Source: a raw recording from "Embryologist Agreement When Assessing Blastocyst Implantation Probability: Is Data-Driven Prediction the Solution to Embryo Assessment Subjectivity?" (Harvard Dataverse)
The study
Embryologists and a model graded videos of human IVF embryos for implantation probability, to examine how far such assessments agree and how subjective they are. There are no treatment or control groups.

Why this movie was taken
It is one recording of the collection, which was assembled for grading; it was not chosen for any particular event and may be uneventful. One living human embryo sits in a round microwell of a time-lapse incubator (EmbryoScope-type, inferred). Grey is label-free transmitted light at one focal plane; there are no fluorescent markers. The large ring is the well wall. 481 frames, about 15 min apart, run from 0.7 h to 120.8 h on the instrument's clock (zero not stated; inferred to be insemination): frame 100 = 25.5 h, 200 = 50.4 h, 300 = 75.6 h, 400 = 100.5 h. No treatment is recorded; insemination method, culture conditions, this embryo's grade and its outcome are not given. Pixel size is unknown. The 718 source frames were resampled to even steps, so an occasional frame repeats; a later part with no embryo in view was cut. Compressed source, shrunk to 360 px, labels blanked, not registered. Abrupt whole-field changes of position, focus or brightness are probably instrument or dish handling.

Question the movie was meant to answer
What visible changes does this embryo undergo during culture, and when, as a basis for judging its implantation probability?

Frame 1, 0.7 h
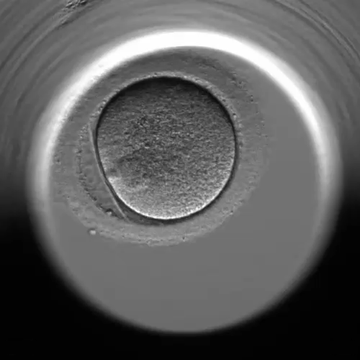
The system is a single human egg at the very start of culture, very probably just inseminated, still one large cell inside its glycoprotein coat, the zona pellucida. After sperm entry, such an egg normally finishes meiosis II, extrudes a second polar body, and forms maternal and paternal pronuclei that meet and break down before first cleavage at roughly a day. Early divisions run on maternal stores and split the cytoplasm without growth. The embryonic genome takes over mainly around the four- to eight-cell stage; the cells then compact, and outer trophectoderm pumps fluid to form a blastocyst by about day five. The recording follows which of these steps this embryo achieves and when, as evidence for grading its implantation potential.

At 0.7 h the cell is undivided and rounded, with finely granular cytoplasm and no pronuclei discernible, as expected this early. It nearly fills the zona, leaving only a narrow perivitelline wedge on one side, where a straight line runs beside the cell; this may be a separated inner zona layer. No polar body is clear in this focal plane. Few cumulus cells remain, so the egg was probably stripped for ICSI, but the frame cannot prove that or fertilization.

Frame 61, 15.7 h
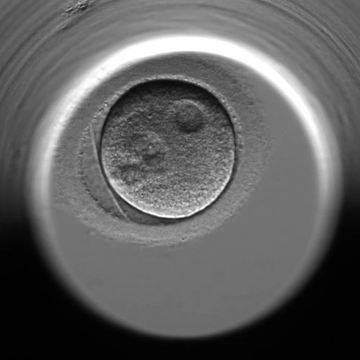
The egg has been activated and become a zygote-like cell that is rebuilding a nucleus. Near the cell centre a rounded area emerges from the granular cytoplasm around 13 h, and by 15.7 h it holds small bright grains that are probably nucleolar precursor bodies, which makes it a likely pronucleus. Pronuclei swell as chromatin decondenses and proteins are imported through a new envelope, with DNA replication going on inside. A second pronucleus may lie out of this focal plane; two would make fertilization likely, whereas one alone could mean parthenogenetic activation.

A smooth body nearer the cortex behaves differently. A faint spot at about 4 to 5 h becomes a sharply bounded circle by 8.2 h, then enlarges steadily while shifting outward, reaching nearly a quarter of the cell's width by 15.7 h. It appears early for a pronucleus and shows no grains while the central area does, so it is probably a vacuole or an aggregate of smooth endoplasmic reticulum, although a pronucleus with its nucleoli out of focus is not excluded. No second polar body is clear. The cell remains undivided and has drawn in slightly from the zona.

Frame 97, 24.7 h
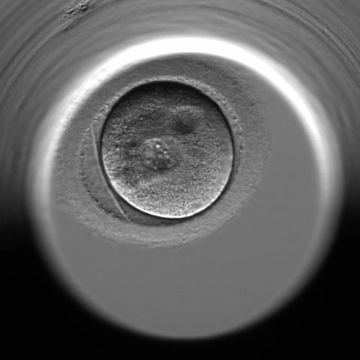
The zygote is still in its first cell cycle, with nuclear structures intact and no cleavage. The smooth body near the cortex kept swelling to about 30% of the cell's width at 20 to 22 h, then narrowed to roughly two-thirds of that by 24.7 h, while the granular central nucleus became more distinct. Pronuclei normally vanish within minutes when their envelopes break down, so this gradual narrowing does not look like breakdown; the body may be leaving the focal plane or losing fluid. It still shows no nucleolar grains, which again fits a vacuole or an aggregate of smooth endoplasmic reticulum.

The central region has crisp bright grains, probably nucleolar precursors, and from about 24 h a faint second arc beside them. That is probably the rim of a second pronucleus overlapping the first, with grains gathered near their interface, but one plane cannot settle the count. In many embryos pronuclei fade at about 22 to 25 h, so breakdown may be close.

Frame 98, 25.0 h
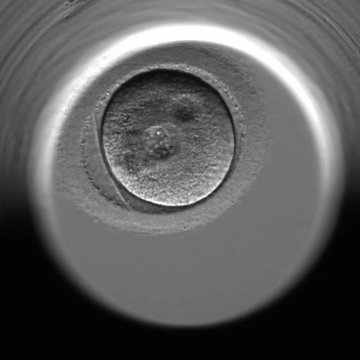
The zygote has not yet entered visible mitosis: over these 15 minutes its nuclear envelope stays intact and the cell stays round and undivided. The central nucleus keeps a sharp, continuous rim on its upper side, and the fainter second arc persists beside it, which modestly supports two overlapping pronuclei over a chance texture, although one focal plane still cannot settle the count. The bright grains inside look slightly rearranged. Nucleolar precursors do drift with the chromatin they are attached to, but a small focus change could give the same impression, since the whole dish shifted between frames.

The smooth body near the cortex remains as a dim patch with no grains or clear rim, so it adds nothing new about its identity. Persisting envelopes imply that the mitotic kinases, chiefly CDK1 with cyclin B, have probably not yet reached the level that dismantles the nuclear lamina.

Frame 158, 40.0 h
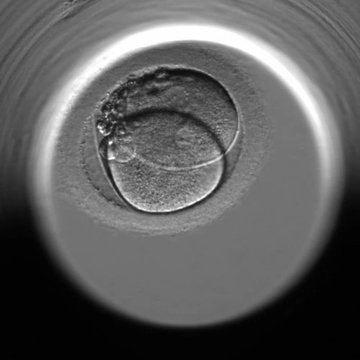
The zygote completed its first mitosis, and the embryo is now a two-cell stage in interphase. The overlapping nuclear outlines and their grains are still present at 27.7 h and gone by 28.0 h, the abrupt loss expected when the envelopes break down at mitotic entry. By 30.0 h the undivided cell is flattened and elongated, probably as mitosis reshapes its cortex, and by 30.2 h it has cleaved. That is about 3 h later than the 26 to 28 h averages among embryos that reached blastocyst in one large series (PMC7365527). The dim cortical patch outlasts the nuclei and passes into one blastomere, further evidence that it was not a pronucleus.

Cytokinesis left two large blastomeres and a cluster of lumps on one side, probably fragments pinched off by an unstable cortex; these look smaller and more numerous by 37.5 h. One smooth vesicle there could be a polar body. Soon after cleavage granules withdraw from the cortex, leaving a clear rim that later disappears, probably as organelles redistribute.

From about 36.5 h the blastomeres overlap in view, having shifted within the zona. By 38.0 h a faint round nucleus is visible in each, so envelopes have re-formed and neither cell looks multinucleated in this plane. Neither has divided again.

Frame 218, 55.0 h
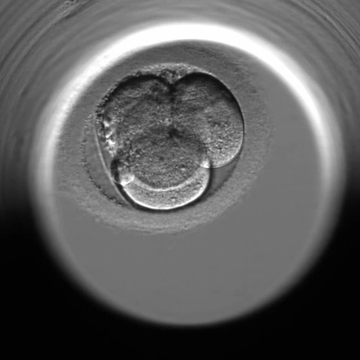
The embryo has completed its second round of cleavage and is now probably a four-cell embryo resting in interphase. Both nuclei fade by 41.0 h and the cytoplasm turns evenly granular, as expected at mitotic entry. The blastomeres are still whole at 42.5 h; between 42.7 and 43.2 h each is cut by a furrow, so the two divide almost together. The daughters then stay angular and ruffled, with granule-poor edges, until about 46 h, probably while cortex and organelles settle after cytokinesis. They have rounded up by 47.5 h. Three are clear; an arc inside the lower cell is probably the edge of a fourth lying behind it, although one plane cannot prove this.

The two-cell stage lasted about 12.5 to 13 h, only an hour or two longer than averages from embryos that reached blastocyst (PMC7365527), so the embryo mainly carries its late first cleavage forward. The blastomeres then settle into broader contact, probably through adhesion, without dividing again by 55.0 h. That pause is not yet evidence of arrest. The fragment cluster has become less conspicuous, whether by resorption, dispersal between cells or hiding behind them.

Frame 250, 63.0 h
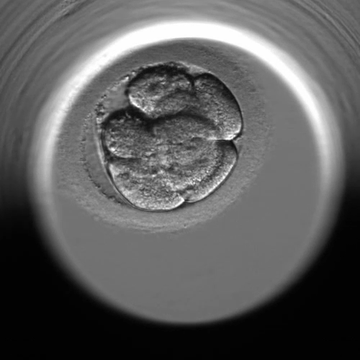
The embryo has ended its four-cell pause and gone through most or all of its third cleavage round, so the pause was interphase and not arrest. The blastomeres stay whole through 59.0 h. By 60.2 h new furrows divide the side facing away from the fragments and the lower part of the embryo, so probably two cells cleaved within about an hour. The large upper blastomere on the fragment side is still whole at 61.8 h, then by 63.0 h a deep cleft separates two smaller cells there.

Five blastomeres are distinct, and overlapping arcs near the centre suggest six to eight in all. The divisions cluster within about 4 h, a fairly tight spread that suggests similar cell-cycle timing, though later than in many IVF embryos. The daughters are smaller because the cytoplasm is divided without growth. Their clefts remain sharp, so they have not compacted. In human embryos this is about when the embryonic genome takes over, but that cannot be seen here.

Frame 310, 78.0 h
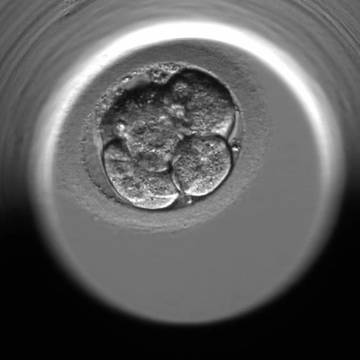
The embryo has paused near the eight-cell stage and is probably beginning to strengthen adhesion on one side, without clearly starting a fourth cleavage round. At 65.5 h, six or more rounded blastomeres overlap around the centre, fitting the earlier estimate of six to eight; by 68.0 h they have packed more closely. Between 68.0 and 73.0 h the upper cells' outer contour smooths and the boundaries on the fragment side blur, while the lower cells keep sharp clefts.

In human embryos, E-cadherin contacts and cortical actomyosin tension drive such flattening as compaction. Here it is patchy and reversible at best: a notch reopens between the upper cells by 75.5 h, and the lower cell away from the fragments is rounder by 78.0 h, perhaps nearing mitosis or simply loosening. Overlap and dark shading could also hide boundaries. Cells draw back from the zona in places, and small vesicles, probably fragments, appear in the gaps from 75.5 h. A pause of this length does not establish arrest.

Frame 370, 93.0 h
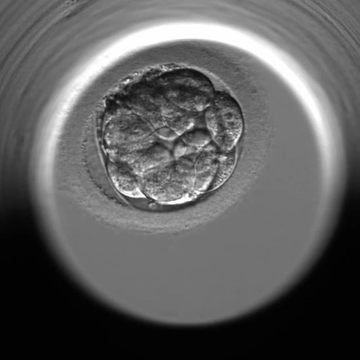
The embryo has completed much of its fourth cleavage round, compacted into a morula and is probably starting to collect fluid between its cells. By 80.5 h smaller rounded blastomeres replace several larger ones, and more clefts appear by 83.0 h; this rules out arrest at eight cells and makes approaching mitosis the better reading of the rounding at 78.0 h. Overlap prevents an exact count.

Between 83.0 and 88.0 h internal boundaries fade and the centre becomes one broad, smooth mass, far more complete than the patchy flattening before. E-cadherin adhesion and actomyosin tension probably drive this. Several rounded cells on the side away from the fragments and at the lower edge remain incompletely incorporated.

By 93.0 h thin cell outlines reappear and smooth, angular spaces open near the centre. They may be early lumens, which outer cells normally enlarge by pumping sodium and drawing water behind tight junctions, but partial decompaction or a focal change could also expose them. No single blastocoel is established.

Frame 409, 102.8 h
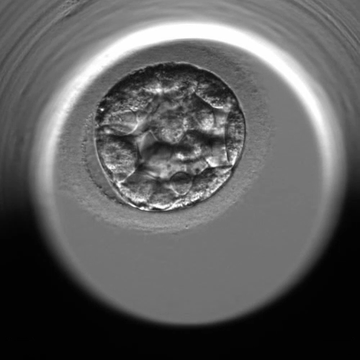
The embryo has become an early blastocyst, pumping fluid into a cavity, losing it abruptly and refilling it after a false start. The central spaces join by 94.8 h, and by 96.3 h one broad cavity lies against flattened outer cells on the side away from the fragments. This favours early lumens over decompaction for the spaces at 93.0 h.

Between 97.0 and 97.5 h the cavity nearly vanishes, and the embryo draws back from the lower zona. That retreat argues for real collapse over a focal change. Fluid probably escaped through a brief breach in the tight junctions. Just before, between 96.5 and 97.0 h, a large rounded cell on the fragment side gives way to smaller profiles; a division there could have opened the leak, but pressure or contraction could also have done so. A small cell or fragment sits excluded beside the zona.

Spaces reopen by 98.8 h, then shrink again while outer cells away from the fragments pull off the zona between 99.3 and 100.5 h, suggesting a second, smaller loss. The cavity then refills, and by 102.8 h fluid presses the outer cells into a continuous rim against the zona, implying a resealed, pumping trophectoderm. Rounded cells still cross the cavity, so no inner cell mass can be assigned confidently.

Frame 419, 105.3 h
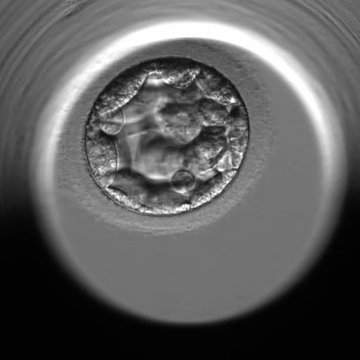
The embryo is now expanding as a blastocyst. The trophectoderm is holding its seal and pumping faster than fluid leaks out, with no second collapse. The embryo widens steadily by roughly 8 to 10%, about a quarter to a third more volume if near-spherical. By about 104 h it closes the remaining gap beside the zona, and the zona then looks slightly thinner, probably from internal pressure. The outer cells flatten into a thinner rim as the separate spaces merge into one broad cavity. Na⁺/K⁺-ATPase on their inner faces probably drives the water influx.

The rounded cells that crossed the cavity at 102.8 h draw together into a lobed, granular clump attached to one wall, making it a reasonable inner cell mass candidate, though still loose and seen in one plane. Fine strands linking it to the opposite wall resemble the cellular bridges reported in other expanding blastocysts. A small round body by the trophectoderm stays separate, perhaps an unincorporated cell or fragment.

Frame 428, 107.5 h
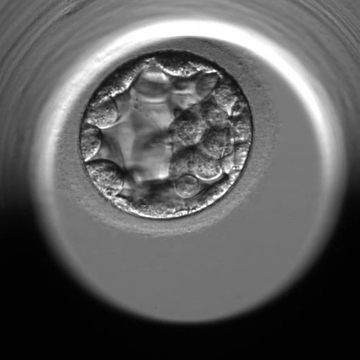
The blastocyst keeps expanding with no collapse, while its inner cells gather against one side. The embryo widens by about another 5%, roughly 15% in volume if near-spherical, so trophectoderm pumping still outpaces leakage. From 106.3 h the lobe projecting into the cavity draws back toward the wall, and by 107.5 h several rounded, granular cells sit together there. This strengthens the inner cell mass assignment, though their clefts remain distinct and the group is only loosely packed. Adhesion and cortical tension probably pull them together as the cavity widens.

The trophectoderm opposite changes faster. A long, smooth-faced cell becomes angular by 106.8 h, and by 107.3 h rounded cells separated by a deep cleft occupy its place. It has probably divided within the wall, but a slight rotation could bring different cells into focus.

Faint, broad panels now cross the cavity, so some strands I called bridges may instead be borders of trophectoderm cells above or below the focal plane. The small round body remains separate.

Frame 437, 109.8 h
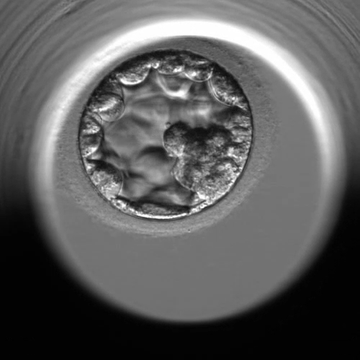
The blastocyst has paused its expansion and is consolidating its inner cells. Its diameter dips by nearly 2% between 108.3 and 109.0 h, about 5% of its volume if near-spherical, and by 109.8 h is back almost where it was at 107.5 h. Leakage or contraction of the wall briefly outpaced fluid pumping, and over the whole interval the two roughly balanced.

The separate rounded cells on the inner cell mass side lose their clear clefts by 107.8 h, and between 108.3 and 109.8 h they draw into one dense, granular mass against the wall. This strengthens the inner cell mass assignment. Adhesion and cortical tension probably drive the packing, though overlapping cells could also hide boundaries. One lobe still projects into the cavity, with a tiny bleb on it from 109.0 h. The small round body meets the mass at 108.3 h and cannot be made out from 108.8 h; it may be absorbed or simply hidden.

The trophectoderm away from the mass shows more bulging cells by 108.8 h where smooth stretches had been. This comes as the diameter nears its low point, so slackening of the wall probably let cells round up, although divisions or a slight rotation could contribute, since so many sectors change together.

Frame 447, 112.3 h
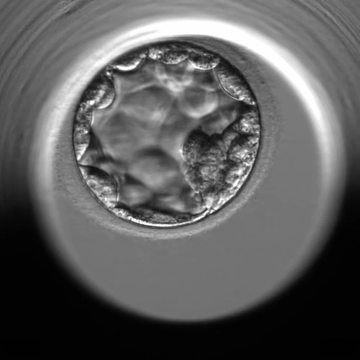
The blastocyst has broken out of its plateau and is expanding again, so the stall was a pause and not the limit set by the zona. Its diameter holds until 110.5 h, then grows steadily by about 7 to 8% by 112.3 h, roughly a quarter more volume if near-spherical. Trophectoderm pumping again outpaces leakage, with no collapse. The zona band looks thinner, as expected if internal pressure is stretching it, but it remains unbroken.

The same bulging trophectoderm cells can be followed around the wall, making much rotation unlikely here. Several flatten as the wall stretches, and the rounded panels across the cavity become clearer, supporting their reading as trophectoderm cells above or below the focal plane.

The inner cell mass draws toward the wall from 111.0 h, its projecting lobe merging into a smoother outline. Adhesion and cortical tension probably continue compacting it. Clefts now set it off from rounded cells at the adjacent wall, possibly polar trophectoderm.

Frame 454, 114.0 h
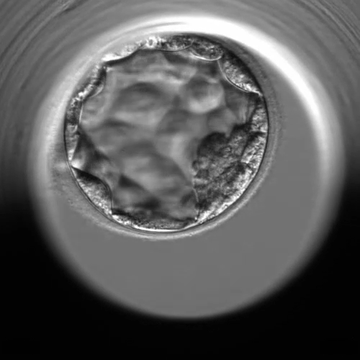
The blastocyst keeps expanding without collapse. Its diameter grows by another 6 to 8%, roughly a fifth to a quarter more volume if near-spherical. Trophectoderm pumping therefore still outpaces leakage, and its tight junctions are holding under rising stretch. The zona's inner edge moves outward more than its outer edge, so the band narrows as expected under internal pressure; there is no breach or herniating cell.

The trophectoderm pays for this growth in shape. Bulging cells on the side away from the inner cell mass flatten into the wall from 113.3 h, and the panels across the cavity broaden. Stretching existing cells probably supplies most of the extra surface, as no division is clear. Several cells still bulge, so thinning is uneven.

The inner cell mass flattens toward its wall, its projecting lobe shrinking, and a sharper curved boundary separates it from the adjacent outer cells by 113.8 h. This supports calling those cells polar trophectoderm, although a single plane cannot prove their identity.

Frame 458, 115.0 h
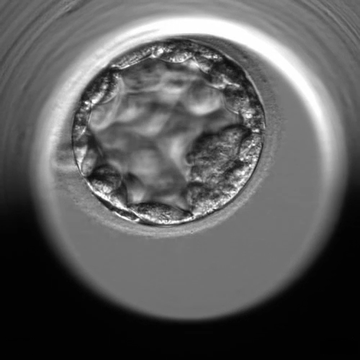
The blastocyst has reversed from expansion into a partial collapse. It widens by about 2 to 3% until 114.5 h, then loses about 3% of that diameter by 114.8 h and 8% by 115.0 h, a little over a fifth of its volume if near-spherical. Fluid loss now clearly outpaces pumping, but the cavity stays open, unlike the near-total collapse at 97.8 h.

The zona's inner edge follows the embryo inward and the band thickens again, so its earlier thinning was at least partly elastic stretch. The trophectoderm also shortens and thickens, with flattened cells bulging inward nearly all round, which argues against a focus change. A narrow gap opens beneath it at the lower wall.

A bulging cell there becomes a pair of rounded profiles from 114.8 h, as shrinkage begins. It may be dividing and loosening its tight junctions, a possible leak site, or simply rounding as tension falls. The inner cell mass thickens into a blunter mound but remains attached.

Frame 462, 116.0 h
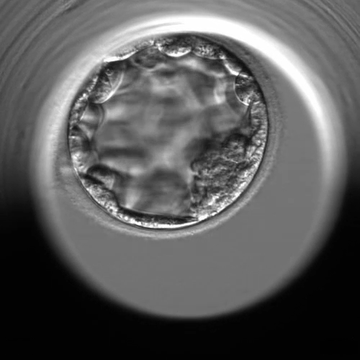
The blastocyst has sealed its leak and is refilling, so the collapse was brief and reversible. Its diameter has stopped falling by 115.3 h, then rises about 1 to 2% per frame to 116.0 h, roughly 4 to 5% in all, recovering about half of the lost volume if near-spherical. Loss was much faster than recovery, which fits a transient breach followed by slow ion pumping through restored tight junctions.

The gap beneath the lower trophectoderm closes by 115.3 h, as the adjacent rounded pair loses its round outlines. That return favours low-tension rounding over division, though neither is proven and the leak site stays unknown. The lowest wall then stretches into a thin strip, while cells elsewhere still bulge, so tension or stiffness probably differs between cells.

The inner cell mass stays attached and flattens back toward its wall, keeping a tiny bleb on its cavity face. The zona shows no breach.

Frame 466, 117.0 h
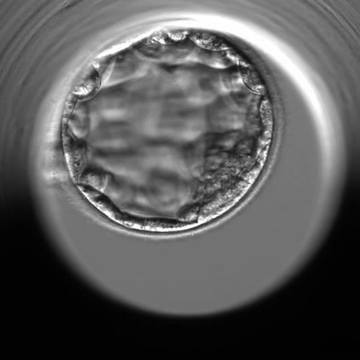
The blastocyst has completed its refilling and ends slightly beyond its pre-collapse size, so its trophectoderm has sealed well enough to hold rising pressure. It widens fairly steadily by about 5 to 6%, roughly a sixth to a fifth more volume if near-spherical, passing its earlier maximum at about 116.8 h, with no second leak. Regaining in nearly two hours what was lost in about half an hour supports slow ion-driven water entry after a fast escape. The zona thins again without a breach, further evidence that it is being stretched elastically.

Trophectoderm cells flatten again as the wall spreads. The tapering process between the inner cell mass and the adjacent wall shortens from 116.5 h and is absorbed into that wall, probably drawn out by stretch. Domed cells remain on the opposite side, so thinning is still uneven.

The inner cell mass stays broad and attached, projecting less into the cavity. A small cell profile appears at its lower margin by 116.5 h, becoming a wedge by 117.0 h; this may be a trophectoderm cell at the border, but no division is visible.

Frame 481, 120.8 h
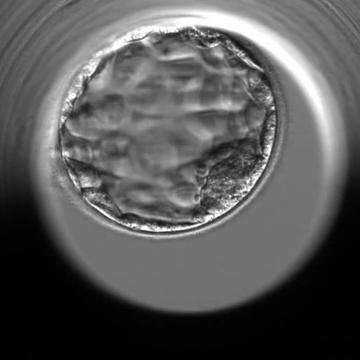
The blastocyst has largely stopped growing and is reorganising its inner cell mass. Its diameter stays within a few percent, dipping by 1 to 2% around 119.8 to 120.3 h and ending about 2% wider, so pumping roughly balances leakage and zona resistance, with no marked collapse.

From 118.3 h the broad, lumpy inner cell mass draws away from the neighbouring wall into a tighter mound, with a sharp, rounded cavity face by 120.3 h. Adhesion and cortical tension probably drive this, although slight rotation could sharpen its edge. Small vesicles line that face at 120.8 h, perhaps blebs or dying-cell remnants; they do not identify primitive endoderm.

The trophectoderm remains uneven: the domed cell on the wall away from the mass flattens, while angular cells persist lower down. More cell outlines cross the cavity, but no division can be followed.

The recording ends with an expanded, unhatched blastocyst inside an intact zona. Despite its late first cleavage, one near-total collapse and one partial one, the embryo formed an apparent inner cell mass and trophectoderm, judged by position and shape alone; implantation remains unknown.

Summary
A human embryo divides a fixed cytoplasm into smaller cells, binds them together, then uses its outer epithelium to pump fluid into a cavity. Here a smooth body, probably a vacuole or membrane aggregate, grew from about 4 to 5 h. A grain-bearing central nucleus, probably two overlapping pronuclei, persisted at 27.7 h and was gone by 28.0 h. Two cells were present by 30.2 h, probably four by 43.2 h, and about six to eight by 63.0 h. After another cleavage round, internal boundaries faded between 83.0 and 88.0 h as the morula compacted. One cavity formed by 96.3 h, almost vanished between 97.0 and 97.5 h, began to reopen by 98.8 h and refilled after a second retreat from the zona at 99.3 to 100.5 h. Trophectoderm then expanded it in bursts, with a plateau near 108 to 110 h that included a slight contraction, a partial collapse at 114.5 to 115.0 h and recovery by 117.0 h. By 120.8 h a tightened inner cell mass lay inside a widened, thinned, unbroken zona. Adhesion and Na⁺/K⁺-ATPase pumping are inferred from other work.

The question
The movie answers partly. It shows the sequence and timing clearly: an undivided egg (0.7 h), probably four cells (55.0 h), an early blastocyst with a crowded cavity (102.8 h), and an expanded blastocyst with a distinct inner cell mass and continuous trophectoderm wall (114.0 and 120.8 h). If clock zero is insemination, the embryo reached two and four cells about 3 and 5 h later than top-graded blastocysts in one series (means 26.8 and 38.2 h), yet its first cavity at 96.3 h was not late (mean start of blastulation 104 h; PMC7365527). For grading, the favourable signs are cleavage without arrest, compaction, timely cavitation, both apparent lineages and repeated re-expansion. The less favourable signs are late early divisions, fragments, patchy first compaction, uneven trophectoderm and the near-total early collapse. In one series, blastocysts that lost more than half their volume implanted less often (PMC6993169), though here the volume lost from the young cavity was not measured. Pronuclear number, exact cell counts and lineage identity stay uncertain in one unlabelled plane. Implantation probability cannot be determined, because grade, chromosomes and outcome are absent.

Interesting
1. The zygote carried a smooth cortical body that swelled to about 30% of the cell's width at 20 to 22 h, then shrank, outlasted the nuclei and passed into one blastomere. It could be a vacuole or a smooth endoplasmic reticulum aggregate, with possible effects on calcium handling; I am fairly sure it was not a pronucleus. Focal stacks, or ER and lamin labelling in donated zygotes, would test this.

2. The blastocyst lost about a fifth of its volume within half an hour by 115.0 h but took nearly two hours to regain it. This fits a brief junctional breach followed by slow pumping; by the 50% threshold of PMC6993169 it counts as a contraction. Before the larger loss at 97.0 h, a big rounded cell gave way to smaller profiles, so division may have opened the wall. I am confident of the asymmetry, less so of the cause. Tracer dye, labelled tight junctions and mitotic markers during collapse could locate a leak and test whether division opens it.

3. A straight line beside the egg persists at 55.0 and 102.8 h, but merges into the surrounding band as the blastocyst expands and is no longer discernible by 107.5 h. It may be a separated inner zona layer pressed back outward; this is tentative. Polarised-light imaging through several planes, or ZP-protein staining, would test it, and comparison across the deposit could show whether it affects expansion.

